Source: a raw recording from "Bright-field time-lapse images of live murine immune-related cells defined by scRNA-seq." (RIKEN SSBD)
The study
The depositors filmed single live mouse cells, isolated each with an automated cell picker and profiled it by single-cell RNA sequencing, which gave its type. One set covers three cell lines (T cell, leukemia, hematopoietic progenitor); another covers primary blood CD4+ T, CD8+ T and B cells.

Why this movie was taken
It is one of many recordings that pair a cell's bright-field images with its sequencing-defined type; it was not chosen for a particular event. This cell was typed as leukemia cell line; the three lines were apparently imaged as a mixture (inferred from the file name). No treatment, stimulus or control is recorded; medium, temperature and substrate are unknown. Greyscale transmitted light, Nikon Ti2-E, 20x objective, one focal plane, no fluorescent marker; brightness is optical contrast and depends on focus. 30 frames, 1 min apart, 0 to 29 min. The 32 x 32 µm crop was enlarged 4x to 400 x 400 pixels (0.08 µm per pixel shown), which adds no real detail; contrast is fixed. The crop appears re-centred on the cell in each frame, so travel across the dish cannot be judged.

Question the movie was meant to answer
What do the outline, size and internal bright-field texture of this cell look like over 29 min, and do they change?

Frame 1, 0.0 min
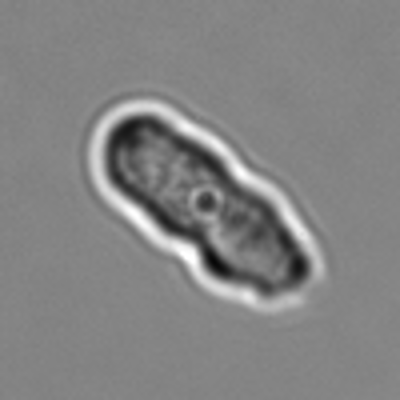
This is a single mouse leukemia-line cell, a blood-derived cell whose outline is set by an actomyosin cortex under the plasma membrane. In other leukocytes, a resting cell in suspension is held nearly round by cortical tension. A polarised cell breaks that symmetry, with actin polymerisation pushing out a front while myosin II contracts the sides and rear. Nothing is labelled here, so contrast comes from refractive index and thickness. The recording asks how much shape and internal texture vary over half an hour in a cell whose identity is known from its transcriptome. No stimulus is recorded.

The cell starts far from round, about 20 µm long and 7 µm wide, with a shallow waist between two lobes. One end is blunt and smooth with a strong halo. The other is irregular, and its halo weakens at the tip, so the cell is probably thinner there, perhaps as a protrusion. The continuous edge and granular interior suggest an intact cell. A round, ringed body about 2 µm across sits near the waist, probably a vacuole or lipid droplet; the nucleus cannot be outlined.

Polarised, amoeboid-like shape is my favoured reading. The waist could instead be an early cleavage furrow, or a constriction around the nucleus. Deepening of the waist would favour division; shifting or disappearance would favour shape remodelling.

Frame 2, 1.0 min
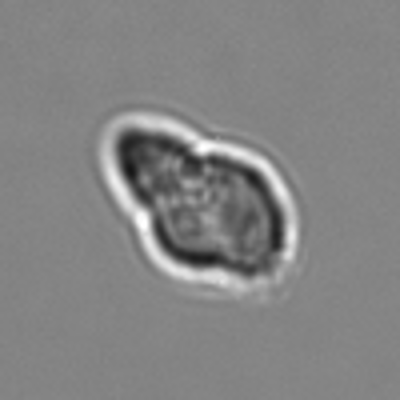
The cell crawls toward its irregular end while remodelling its whole shape, so this end is the probable front. Against the faint, fixed background texture its centre moves about 5 µm in this minute. The opposite end follows by nearly 6 µm while the irregular end gains only about 2.5 µm, so the cell shortens from about 20 to 17 µm mainly by pulling in its rear; passive drift would carry both ends alike. Myosin II contraction has probably squeezed cytoplasm out of the narrowing rear lobe into the front one, which broadens to about 10 µm. The edge stays continuous apart from the same weak-halo tip.

The waist now lies much closer to the narrow end, yet its notches stay within about 1.5 µm of their old place on the dish. The body has therefore probably moved forward through a constriction, as in migrating lymphocytes, where constrictions pass rearward along the cell. Two very unequal lobes weaken the cleavage-furrow reading. The ragged, low-contrast fringe at the broad end fits a thin actin-driven front.

Granules now cluster near the waist. The ringed body is no longer recognisable; it may have moved out of focus, or be the dark spot beside the notch.

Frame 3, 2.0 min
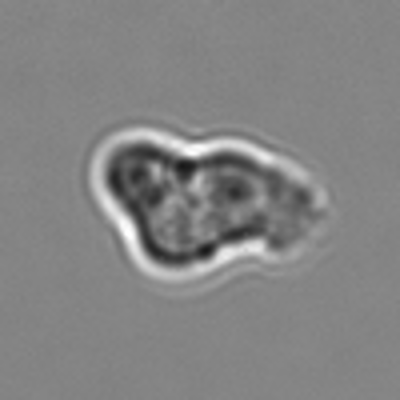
The cell is pushing out the end I took for its front, which strengthens the polarised, amoeboid reading. The narrow ragged fringe has become a lobe about 5 µm long with a weak halo, much lower contrast than the body and an irregular rim. Actin polymerisation probably drives this thin protrusion. A bleb is less likely, since blebs are usually smooth and rounded, though a one-minute interval could hide one.

The front also points in a new direction, turning the long axis by roughly 25 to 30°, either by steering or by rotation of the whole cell. A new indentation on one flank just behind the protrusion fits local cortical contraction, or simply the boundary between thick body and thin front. The older notch persists on the opposite flank, with the dark spot still beside it, while its partner has softened into a shallow curve. This uneven change argues further against a cleavage furrow.

A rounded area with a dark centre now shows in the forward body; it could be nucleus with nucleolus, or a vacuole.

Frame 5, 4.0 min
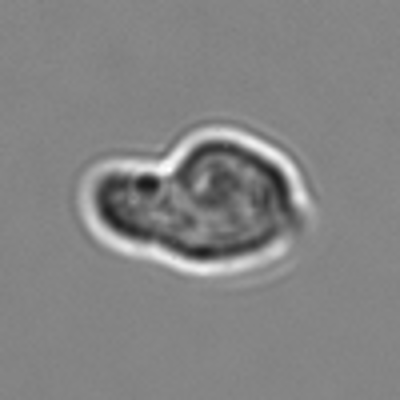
The cell is moving its bulk forward into the protrusion and hauling in a narrow rear, as a crawling leukocyte does. At 3 min the thin front has become a tapered lobe with a dark, sharp margin, so it has probably thickened as cytoplasm flowed in, and the cell is about 19 µm long. By 4 min that taper has merged into a rounded forward body about 10 µm wide, the cell has shortened to about 17 µm, and only a small weak-halo tip remains at the front. The shortening comes from the rear, whose end advances nearly 4 µm over the dish in this minute while the front still gains about 2 µm. Extension and rear retraction thus dominate in turn.

The side bulge of 3 min has flattened, while the rear is now a lobe about 5 µm wide that resembles a uropod, probably shaped by myosin II. The waist tightened on both flanks at 3 min, but by 4 min only one notch is deep, which argues against steady furrow closure. The dark spot now lies behind that notch, inside the rear lobe. It persists and is about 2 µm across, so it may be the early ringed body at another focus. The mottled round area in the forward body could be the nucleus, still unproven.

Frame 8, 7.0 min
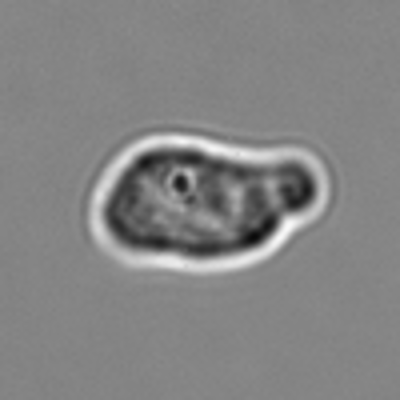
The cell reverses: it stops, then drives its bulk toward its old rear and begins to move that way, so my front and rear labels no longer hold. Through 5 and 6 min the thin tip disappears and the forward body rounds up, with a brief dent on one flank; between these frames both ends hold nearly still on the dish, as if protrusion had stalled. Within the next minute the former rear lobe swells to about 9 µm wide and its margin pushes some 2 µm outward, while the former front shrinks to a knob about 4 µm across. The cell's centre shifts back by about 2.5 µm.

Probably the cortex contracted at the old front and relaxed at the old rear, driving cytoplasm back through the waist. Simple end-over-end rotation fits poorly, because the ringed body stays within about 2 µm of its place on the dish, now inside the broad part.

The dark spot regains its bright ring at 6 min, supporting its identity as the early ringed body, a vacuole or droplet whose look varies with focus. The old notch is gone, making a cleavage furrow very unlikely. The possible nucleus is no longer distinguishable.

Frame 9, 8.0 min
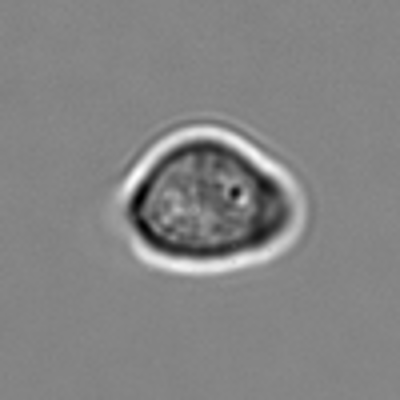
The cell pulls in its old front and moves on toward its old rear, as expected after the reversal. The knob end withdraws about 6 µm over the dish while the opposite end advances about 2 µm, so the length falls from about 17 to 13.5 µm and the width rises only slightly, to about 10 µm. The knob has probably retracted and merged into the broad, dark-rimmed cap now at that end, as cortical tension shortened the body. The projected area falls by about a sixth, which suggests a thicker cell rather than lost volume, though one focal plane cannot prove it.

The leading end has narrowed to a point where the halo breaks, with a faint grey patch about 2 µm long beyond it. This resembles the earlier low-contrast front, so a thin actin-driven protrusion may be starting there, on the side toward which the cell now travels.

The ringed body lies nearer the cap because the cap was drawn toward it; the body itself stays within about 1 µm of its place on the dish. This again argues against a turn of the whole cell. Much of the interior is now an evenly granular, rounded region, perhaps a nucleus or simply granule-rich cytoplasm.

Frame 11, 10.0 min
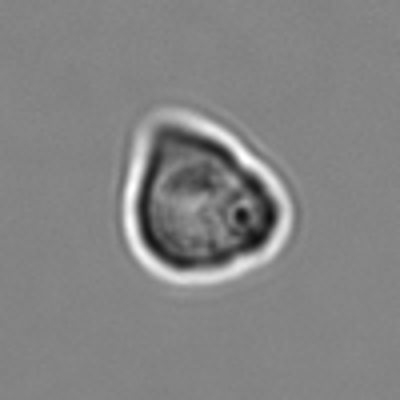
The cell keeps moving toward the side of its faint patch, rounds up on the way, then slows and draws out a new corner. By 9 min the patch and halo gap are gone, while the cell's centre has moved about 4 µm over the dish, the leading margin gaining about 3 µm and the trailing margin over 5 µm. Cytoplasm has therefore probably filled the tentative protrusion, and a faster rear retraction left the cell compact, about 12 by 10 µm. By 10 min travel has slowed to little more than 1 µm per minute, and a corner with a softer halo, perhaps a new actin-driven front, stands well to one side of the previous point.

The end holding the ringed body has narrowed into a short, dark-rimmed lobe with shallow dents on both flanks, probably local myosin II contraction resembling a small uropod. The body now lies about 3 µm from that end and keeps its dark centre and ring. By 9 min it had swung around the cell's centre in the same sense as the pointed end later did, so cell turning may contribute; it hardly swings in the last minute, so the corner itself reflects reshaping.

The interior looks smoother, with a dark oval patch near the new corner; nuclear movement or altered focus could explain this.

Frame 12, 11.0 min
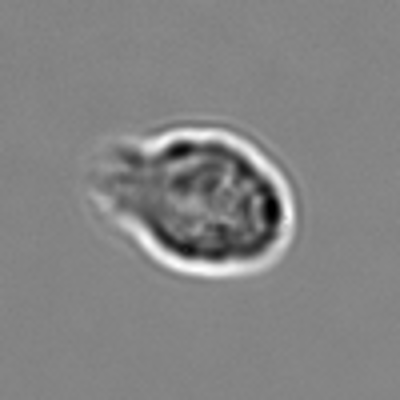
The cell has committed to a new front, throwing out a thin, ragged protrusion about 4 to 5 µm long within a minute, which lengthens it to roughly 16 µm. The lobe extends on the side toward which the cell has travelled since 7 min, so it is a leading sheet rather than trailing retraction fibres. The halo disappears around it and its interior is streaked, as expected of a low sheet with actin-rich ruffles or folds. A smooth bleb fits poorly.

The protrusion lies some 40° from the soft corner at 10 min, so that corner either swung round or was replaced, but it points to nearly the same side as the faint patch of 8 min. The cell has thus kept the general heading it took after reversing. The opposite end follows by about 2 µm and has lost its flank dents to become a broad, rounded rear, so the small uropod-like lobe was transient.

The ringed body is no longer distinct. A dark oval against the rear margin, with a bright arc beside it, may be the same body pushed rearward or defocused, or just thickened edge contrast. The interior is coarser again, and the dark patch now looks split, which could reflect cytoplasmic rearrangement or focus.

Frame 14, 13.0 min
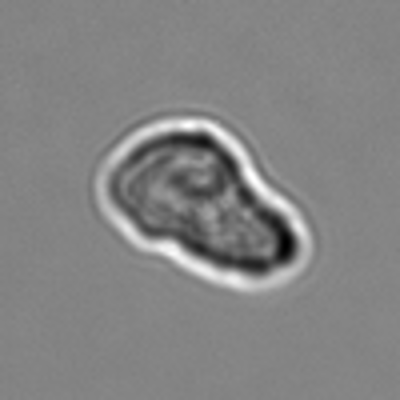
The cell has filled its new front and shifted its bulk forward, repeating the protrude-then-fill sequence of 2 to 4 min in a different direction. By 12 min the ragged, halo-free sheet has become a lobe with a dark, sharp margin and halo, leaving only a small gap at its tip, so cytoplasm probably flowed in and thickened it. By 13 min that end is a broad, smooth lobe about 10 µm wide with a complete halo, while the rear has narrowed to about 6 µm. Myosin II squeezing the rear would explain both changes, though it is not seen directly.

The flank notch at the front's base at 12 min gives way to offset indentations on both flanks, one farther back, as if the cell body were passing through a constriction. Separate contractions are also possible.

The rear dark oval has spread into a crescent along the margin, favouring edge contrast over the ringed body. A dark loop about 3 µm across now lies in the forward lobe; it could be that body, or part of the nucleus.

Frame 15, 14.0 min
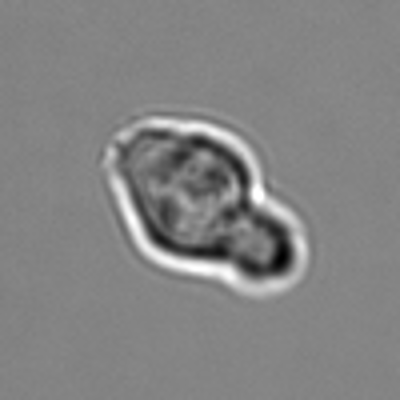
The cell is moving its bulk out of the rear and pinching what remains into a small knob about 5 µm wide, which resembles a uropod. The waist now indents both flanks at nearly the same level, more sharply on one. Since 13 min the forward indentation has been replaced by one about 5 µm farther back, while its partner has shifted little. This supports a cell body advancing through a constriction, though the old dent could have relaxed as a new one formed. Myosin II probably tightens the neck and rear. The very unequal lobes and the earlier waists that came and went still argue against cytokinesis.

The front narrows from a smooth, broad lobe to a blunt point, where the halo breaks over about 2 µm. The cell is probably starting another thin, actin-driven protrusion there, although similar gaps have vanished before.

The dark loop has broken into patches within a rounded, mottled area just ahead of the neck. This may be the nucleus, but refocusing could produce the same change, and the ringed body cannot be identified.

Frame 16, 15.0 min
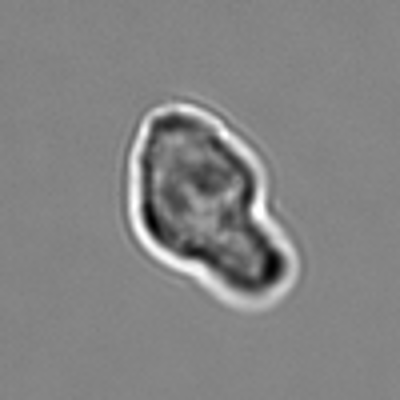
The cell abandons the protrusion suspected at 14 min and steers its leading end toward one flank, tilting the long axis by roughly 20 to 25° while its length stays near 16 to 17 µm. Its centre moves about 2 µm over the dish: the new end advances more than 3 µm while the rear tip follows by only about 1 µm. The old blunt point flattens into a smooth side, and a new rounded end forms with a complete halo. Probably the cortex contracted at the old point while the neighbouring flank expanded by actin polymerisation or a pressure-driven bulge; the smooth outline does not tell them apart. A slight kink and a gap in the dark rim mark the base of this new end.

The interior patches, the deeper notch and the dark spot beside it are carried forward with the cell and keep their arrangement. The bulk therefore followed the new end, while whole-cell turning explains less.

The rear knob persists, but its neck is broader because the shallower indentation has moved forward about 2 µm relative to the cell. That loosening weakens the idea of progressive pinching and further disfavours cytokinesis.

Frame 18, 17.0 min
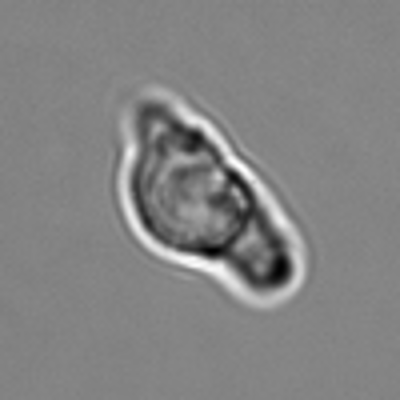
The cell repeats its protrude-then-fill cycle at the leading end while keeping a tail, so polarity has held for several minutes despite the steering. By 16 min a ragged, halo-free fringe breaks out beside the smooth tip, as expected of a thin actin-driven sheet. By 17 min it is a tapered lobe with a dark margin and partial halo, so cytoplasm has probably entered it. The cell lengthens to about 18 µm.

The rear lobe narrows to a tail about 4 to 5 µm wide, resembling a uropod and probably squeezed by myosin II. The old deep notch flattens while a shallow dent appears farther forward on that flank, which fits shifting contraction rather than a furrow.

A rounded region about 8 µm across now sits just ahead of the tail, with a dark curved rear boundary. This is the best candidate yet for the nucleus, perhaps held up at the neck, though a membrane fold or focus change could mimic it. The dark oval seen inside at 16 min might be a nucleolus, but it does not persist clearly.

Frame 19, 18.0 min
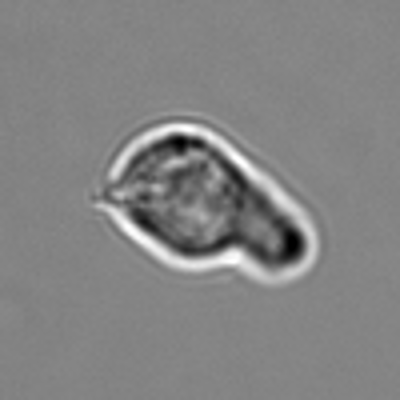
The cell replaces its leading edge but keeps its tail, so it is steering at the front while the rear stays stable. The tapered lobe that filled by 17 min has been drawn back into a smooth, rounded body about 9 µm wide. A dark patch that lay at the lobe's base now sits against the margin, as expected if the lobe collapsed behind it. A pointed, streaked tip about 2 to 3 µm long emerges through a halo gap on the neighbouring flank, probably a new thin actin-driven protrusion. The tail also tilts by about 15°, so turning contributes, but less than the front's shift.

The rear lobe remains 4 to 5 µm wide with its dense end, still resembling a uropod. One notch sharpens while the opposite flank straightens, so contraction around the neck looks uneven.

The dark curved boundary ahead of the tail breaks into faint spots. This weakens my nuclear-edge reading; a fold that relaxed or a focus change fits as well.

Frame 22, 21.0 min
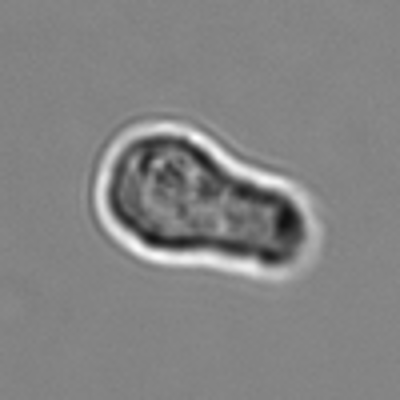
The cell turns its pointed tip into a new broad front, then starts to loosen its tail. By 19 min the tip gives way to a smooth, pale cap about 5 µm wide and 2 µm deep, lying outside a nearly straight dark body edge. By 20 min this end has a rounded margin and complete halo, so cytoplasm has probably filled the cap. A faint arc inside the margin could be old cortex left behind a bleb, or just a fold or edge contrast. Blebbing therefore deserves more weight than I gave it, although a flattened actin sheet still fits.

The neck contracts unevenly: its deep notch switches flanks at 19 min, then relaxes to a shallow waist by 21 min. The tail keeps its dense end until 20 min, then broadens to about 6 µm with a blunt end and a softer halo. Myosin II tension may have eased there, letting cytoplasm re-enter; tilt or focus could contribute. Another reversal is possible, but no protrusion is yet clear at the rear.

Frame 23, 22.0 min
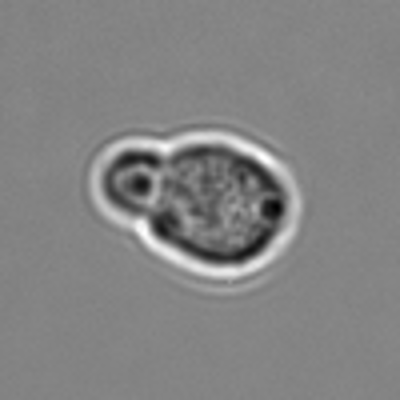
The cell reverses again, as it did at 7 min, and this bears out the tail loosening seen at 21 min. The tail has swollen into a rounded, granular body about 9 to 10 µm wide, while the broad former front has shrunk to a knob about 5 µm across behind a newly sharpened neck. After a minute of almost no travel, the cell's centre moves about 4 µm toward the old tail: the old front withdraws 3 to 4 µm over the dish and the old tail margin advances about 2 µm. Cortical contraction at the old front, with a relaxed old rear, would drive cytoplasm through the neck. The swollen end is smooth, with no thin ragged protrusion, so pressure-driven flow explains it better than a new actin sheet.

A rapid end-over-end turn could look similar. The dark spot at the swollen end lies close to where the tail's dense tip was, which favours reversal, but does not settle it.

The knob holds a second dark spot with a bright ring. My earlier tracking of one ringed body may therefore have confused two vacuoles or droplets, although a small rounded lobe can also produce such a ring optically.

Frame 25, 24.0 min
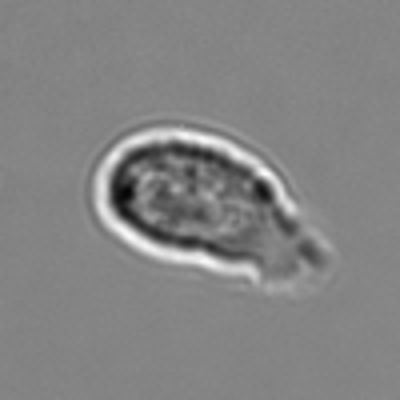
The cell has completed its reversal: it absorbs the old front and builds a new one at the end that was its tail. By 23 min the knob has merged into a compact body about 13 µm long, probably drawn in by cortical contraction, leaving only a slight shoulder. At the opposite end the halo opens and a faint fringe appears. By 24 min that fringe is a ragged, halo-free lobe about 5 µm long, and the cell reaches roughly 18 µm. The lobe's streaks and scarcity of granules fit a thin, actin-rich sheet that excludes organelles, better than a smooth bleb. Pressure-driven swelling at 22 min therefore seems to have preceded actin-like protrusion at this end.

The body narrows to about 8 µm and its rear stays smooth and rounded, so no tail has formed yet. The ringed spot beside the gap at 23 min may be the dark oval now at the protrusion's base. The knob's spot now looks like a dark patch on the rear margin, so it could be a second body or edge contrast.

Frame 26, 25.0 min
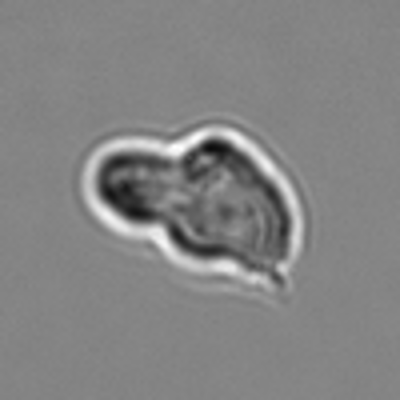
The cell fills its newest front within a minute and squeezes its rear into a lobe, so the reversal has become a renewed protrude-then-fill cycle with a tail. The ragged, halo-free sheet of 24 min has given way to a broad lobe about 10 µm wide with a dark margin and halo, leaving only a tip about 2 µm long at one corner. The cell's centre moves about 5 µm over the dish, among its fastest steps: the rear comes forward nearly 5 µm while the leading edge gains about 2.5 µm. The shortening to about 17 µm is therefore rear retraction, and cytoplasm has probably flowed into the sheet and thickened it.

Notches now indent both flanks, offset from each other, and the rear narrows to about 5 to 6 µm. Myosin II contraction would explain a neck forming this fast, and the lobe resembles an early uropod. The rear dark patch stays inside it.

Faint arcs parallel the new front margin. They could be membrane folds or old cortex, but edge diffraction can mimic them. A dark-rimmed bright spot beside one notch lies within roughly 1 µm of where the earlier dark oval was on the dish, so it may be that body left behind as the front advanced, or a fold at the neck.

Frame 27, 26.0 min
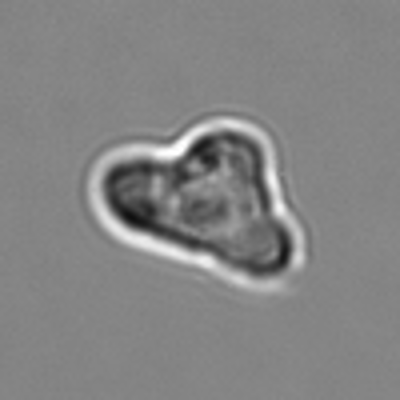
The cell keeps crawling, by about 2.5 µm, but splits its broad front into two lobes, so it now has three: the rear, a rounded side bulge about 6 µm wide, and a leading lobe about 5 µm wide. The flank joining the last two was convex a minute ago and is now concave. Yet this flank still advances about 1 µm over the dish while the lobes on either side gain 2 µm or more, so they have outrun it. Its cortex may be stiffer, but it has not visibly contracted inward. In Dictyostelium, pseudopods that split near the tip in alternating directions give a zig-zag path [PMC2920832]; here both lobes are smooth and neither shows a thin sheet. The ragged tip at the corner has been retracted or filled, leaving only slightly softened halo.

The rear loosens on one side: one notch flattens into a nearly straight flank, with a slight kink farther forward, while the other persists. My early-uropod reading at 25 min was therefore premature.

The bright spot stays beside the persistent notch, now with a denser dark spot next to it, so a vacuole or fold fits equally well. The arcs have changed with the margin, favouring edge optics or shallow folds over old cortex. A mottled patch in mid-cell could be nuclear, but is unproven.

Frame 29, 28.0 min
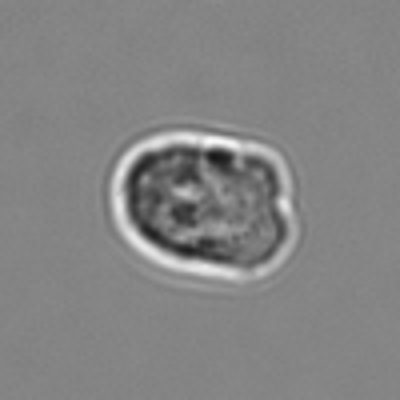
The cell merges its competing lobes, stops, and then pulls its front back into a compact body, so the split at 26 min resolves without either lobe winning. By 27 min the concave flank between them has filled out by about 1 µm into one broad, smooth front, probably as cytoplasm flowed in, while the side bulge and the leading lobe each sank by about 1 µm. The cell's centre hardly moves in that minute. By 28 min the leading margin has withdrawn nearly 2 µm over the dish, and the rear, whose end stays almost in place, has swollen from about 6 to 9 µm wide and lost its notch. The cell shortens from about 16.5 to 14 µm, resembling the compact states at 9 and 23 min, when cortical tension seemed to dominate.

A small dent now marks the leading margin. It could be renewed local contraction or a seam between two new bulges. The halo is softer there, but no thin sheet has emerged.

The dark spot stays at the flank after its notch disappears, now pressed against the margin, which favours a vacuole or droplet over a fold. The front arcs give way to fine granules, so they were probably optical or transient folds; the nucleus remains unresolved.

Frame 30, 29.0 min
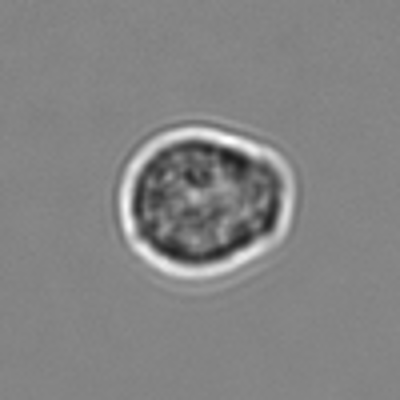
The cell stays compact but shifts its bulk toward the former rear, extending the rounding seen at 28 min without becoming a sphere. It shortens from about 14 to 12 µm. The leading margin withdraws about 2 µm over the dish while the old rear edges outward by less than 1 µm, so the centre has now moved back some 3 µm since 26 min. The old rear is smoothly rounded and about 10 µm wide, while the front shrinks to a blunt cap about 6 µm wide with a shoulder on each flank. Probably the cortex contracted around the front and pushed cytoplasm back, as in the reversals at 7 and 22 min. A third reversal may be starting but cannot be claimed, since no thin protrusion appears at either end.

The dent in the leading margin has gone, so it was a passing contraction or seam. The flank's dark spot is now a smear along the margin beside a shoulder, so edge contrast again competes with my vacuole reading. The interior remains granular, with no clear nucleus.

Over 29 min, the cell repeatedly protruded, filled its fronts, reversed and rounded up. It travelled a path of roughly 65 µm, at about 2 µm per minute, yet ended only about 6 µm from its start. Its waists came and went without dividing it, which supports amoeboid crawling.

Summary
This leukemia-line cell behaves like a polarised amoeboid leukocyte and crawls. In related cells, actin polymerisation pushes out thin fronts, while myosin II contracts the cortex and moves cytoplasm. Neither is labelled here, so these roles are inferred from shape and movement. Travel was measured against the faint, fixed background texture.

The cell began elongated and waisted (0 min) and moved about 15 µm by 5 min, extending a thin lobe (2 min) and filling it (3 to 4 min). It stopped at 5 to 6 min, shifted its bulk to the old rear by 7 min and moved about 10 µm back by 9 min, becoming compact at 8 to 9 min. A ragged sheet at 11 min set a front that filled by 13 min. That polarity held until about 20 min despite steering at 15 and 18 min, with the rear drawn into a uropod-like lobe. The cell slowed from 19 min, its rear loosened at 21 min and swelled by 22 min, and it moved back again, leaving the old front as a knob. This was absorbed at 23 min, and a ragged sheet emerged from the swollen end at 24 min. Competing lobes at 26 min merged, the cell stopped, and it drew in its front to end compact at 28 to 29 min. Its path was roughly 65 µm, but it ended about 6 µm from its start. Waists repeatedly appeared and relaxed without division.

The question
The movie answers clearly for outline and partly for size and texture. The outline changes almost every minute among elongated, lobed, tailed and compact forms (compare 0, 8, 15, 22 and 29 min). Length varies from about 20 µm (0 min) to 12 µm (9 and 29 min), usually with widening as the cell shortens. Projected area falls from about 120 µm² (0 and 3 min) to 93 µm² (8, 9 and 29 min), but one focal plane cannot show whether volume does.

Texture also changes: a distinct ringed body at 0 min, broad soft patches at 15 min and fine granules at 22 and 29 min. The halo stays fairly constant, so a large focus change is unlikely, but cell thickness and the height of its contents could cause much of this. The nucleus was never securely identified. One cell cannot define its type: of three other cells of this line, two changed shape and travelled while one stayed nearly round.

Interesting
1. The cell reversed its travel twice (7 and 22 min) without a recorded stimulus. The reversed travel is measured; that it is a swap of front and rear rather than a turn is well supported at 7 min, because the ringed body stayed nearly in place on the dish, and probable at 22 min. Competition between unstable front and rear signals could explain it. In neutrophil-like HL60 cells, weakly polarised cells reverse more readily, and myosin II keeps the rear deaf to new inputs [PMC8595366]. Faster 3D imaging with actin and myosin II reporters would test it.

2. Thin, ragged lobes were followed within one to two minutes by thick, smooth ones (2 to 4, 11 to 13, 16 to 17, 24 to 25 min). In two of these (2 to 4 and 24 to 25 min) the front gained most first, then the rear caught up by 4 to 5 µm. Actin may open space that contraction then fills. The sequence is clear but the mechanism is not, and blebbing may contribute. Inhibiting Arp2/3 or myosin II separately, with a membrane marker, would separate these.

3. Compact states at 9 and 23 min came after each reversal had begun, when the cell had already moved about 10 and 6 µm in its new direction; the ragged sheets came later, or only just began at 23 min. Withdrawal of the old front and flow to the old rear may therefore set the new direction before an actin sheet does. Confidence is low: there are only two cases, and the movie ends during a possible third. Longer recordings of many cells, with cortical tension measured or perturbed, would test it.

